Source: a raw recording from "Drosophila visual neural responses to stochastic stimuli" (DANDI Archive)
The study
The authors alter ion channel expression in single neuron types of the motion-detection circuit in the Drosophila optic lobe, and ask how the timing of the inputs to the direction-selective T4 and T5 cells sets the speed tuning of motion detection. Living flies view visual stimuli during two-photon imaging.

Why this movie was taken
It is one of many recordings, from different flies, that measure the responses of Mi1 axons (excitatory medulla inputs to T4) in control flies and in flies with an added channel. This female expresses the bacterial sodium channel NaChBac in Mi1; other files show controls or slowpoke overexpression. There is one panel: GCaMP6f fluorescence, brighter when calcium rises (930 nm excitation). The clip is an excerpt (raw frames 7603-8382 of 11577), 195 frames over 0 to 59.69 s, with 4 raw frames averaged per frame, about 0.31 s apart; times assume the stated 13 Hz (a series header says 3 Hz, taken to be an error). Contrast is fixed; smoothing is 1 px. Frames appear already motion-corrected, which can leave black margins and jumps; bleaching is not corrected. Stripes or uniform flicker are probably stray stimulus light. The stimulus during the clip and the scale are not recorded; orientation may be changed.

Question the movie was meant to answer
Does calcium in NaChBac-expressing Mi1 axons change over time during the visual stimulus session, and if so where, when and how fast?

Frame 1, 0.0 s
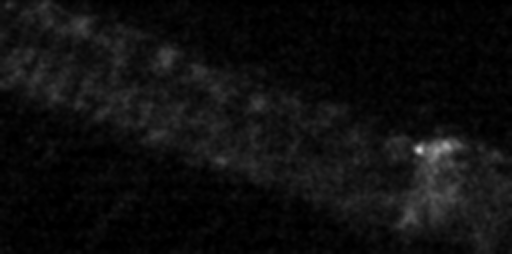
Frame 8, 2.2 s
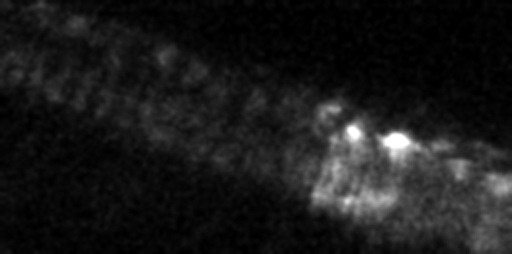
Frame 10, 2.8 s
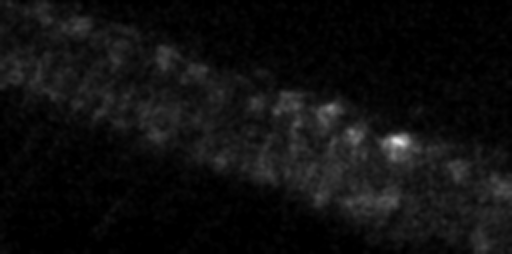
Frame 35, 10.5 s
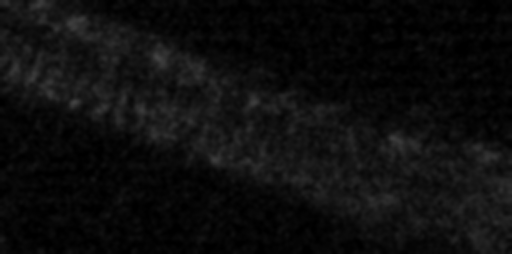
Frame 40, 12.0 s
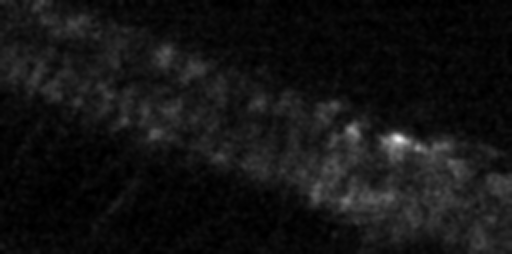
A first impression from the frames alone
All three isolated events fall late in a rest, about 1.5 to 2 s before the next group onset and roughly 20 s apart. Solitary activity appears at 0.0, about 20.6 and 40.0 s; the next group onsets are near 2, 22 and 42 s. No comparable solitary event was noted early in a rest. The first and third events involve what looks like the same column, with its edge branch and deep arbor lit while the dominant column stays dim. Inference: excitability may recover slowly after the stimulus, for instance as NaChBac leaves inactivation, so spontaneous firing becomes likelier late in a rest. A cue in the stimulus sequence every 20 s is an alternative. Three events could also align by chance.

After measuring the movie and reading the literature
Lone flashes between stimuli, timing fits chance
In one fly whose Mi1 neurons carry an added sodium channel, three bright lone calcium events (at two places) occur between visual stimuli, but their seemingly late timing is no stronger than chance, and one of two similar events in other such flies comes earlier.

Tests that came out against the idea or could not be run come first. The late-rest rule needs an event count against rest phase, controls and a stimulus log. Only the first could be attempted: 4 of 5 strong events in 3 of 3 NaChBac clips fall in the later half of the usable rest, and one, in rec_15982685, comes 1.5 s into a 4.4 s rest. Pooled mean phase is ordinary (p = 0.31 by event; 0.33 by site). Two control movies were unusable, and the slowpoke movie, which had no convincing event, had poor sensitivity.

What is seen is clear. Mi1 calcium in this fly follows a 10.0 s cycle, about 5 s of flickering response and 5 s of quiet, and stray light flickers with the active phase. The rests are therefore very probably gaps in the stimulus. Three bright lone events break them. Two, 40 s apart, are one column with edge branch and deep arbor (map correlation 0.90). The third, at 20.6 s, is a small deep-edge spot lasting about 1.5 s. All are large, local increases with no negative counterparts. Events copied into early rest were recovered at full and half size, so decaying fluorescence did not hide strong early ones.

The gaps to the next group, 1.5-2.15 s, match the first reader, but that is only 58-71% into the quiet window. In this movie alone the chance of all three being this late is 0.08, post hoc.

Movement must be mentioned. Frames 1 and 131 have the largest residual displacements of 84 rest frames, and frame 72 the third largest. Fly movement may accompany the column flashes, or the flash may bias motion correction. The deep event's onset and the events in other flies lack this.

Processing could shape but not create the events. Averaging four raw frames blurs onset by about 0.3 s; the excerpt cuts the first event and samples about 60 of 890 s, which alone could give such a phase pattern; a single plane may show part of a larger event.

The column is at most weakly recruited by the stimulus, which weakens recovery from stimulus-driven inactivation. Higher spontaneous activity with NaChBac is cited in PMC12487611, but cause is untested here. The source paper could not be read. I conclude: real sparse events, probably spontaneous, with timing consistent with chance.

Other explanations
1. NaChBac recovering from inactivation, so that late-rest events become likelier (about 7%). The deciding test, a phase histogram over full recordings with controls, could not be run. For: main-movie phases. Against: chance suffices; the earlier event in rec_15982685; the flashing column is at most weakly recruited by the stimulus, so little stimulus-driven inactivation is evident there.

2. A local visual cue or a 20 s stimulus sequence (about 7%). The stimulus log is missing, so this is untested. For: the same column twice, 40 s apart. Against: stray light is steady in rests (SD 0.39 against 1.14 in stimulus epochs), with no deflection at the events; the 20.6 s event is at a different site. A small cue would not show in stray light.

3. Fly movement linked to the column events (about 12%). For: frames 1 and 131 have the largest and second-largest residual displacement of 84 rest frames (1.5 and 1.4 display px, median 0.4); frame 72, the last of the deep event, ranks third, and frames 34-35, at a weak blip, are also in the top five. Against: the onset of the deep event is ordinary (frame 68 rank 24; frame 69 rank 61), as are both events in other flies (best ranks 34 of 69 and 54 of 72). A bright column may itself bias motion correction, so direction of cause cannot be read.

4. Focus shift, noise or bleaching alone (about 2%). Against: large, local, same anatomy twice, no negative counterparts; image correlation away from the column stays 0.95-0.96 in its frames.

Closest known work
PMC12487611 (opened, passages read): NaChBac in Drosophila Kenyon cells. Same: same channel in fly neurons; slow NaChBac potentials over 100 ms, sometimes at the end of a hyperpolarizing step; its introduction cites Park et al. 2016 for increased spontaneous activity in Drosophila and notes that NaChBac can also lower excitability. Differs: cell type, method, no rest-phase analysis in the passages read. Left as new: only that lone single-column events are seen between stimuli in 3 of 3 NaChBac Mi1 clips, without a usable control; the late timing is not established. PMC6079023 (not opened, abstract): Mi1 calcium imaging in layers 8-10 with optogenetic L1 drive; no lone rest events in the abstract. PMC9474608 (source): could not be opened. No paper on rest-phase timing of Mi1 events appeared in the searches.

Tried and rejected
Tests needed but not possible: stimulus log; full recordings; darkness; usable controls. rec_15982233 has no clear rest window, and rec_15983183 has moving margins with detections of both signs (4 negative).

Slowpoke absence is weak: artificial spots of dF/F 2 were recovered only 14/20 early and 12/20 late, and z over 5 gives 7 weak candidate frames. In rec_15982685, z over 5 adds three weak candidate frames, two early and one late.

Frame 7 detections are the stimulus onset, not lone events. Blips at z over 4 were not used for the timing test.

NMF of stimulus frames leaves 24-30% of the column events' energy unexplained against a typical 2%, and that pattern's weight in stimulus frames is at most 0.21. First injection run gave no output and was replaced by a check.

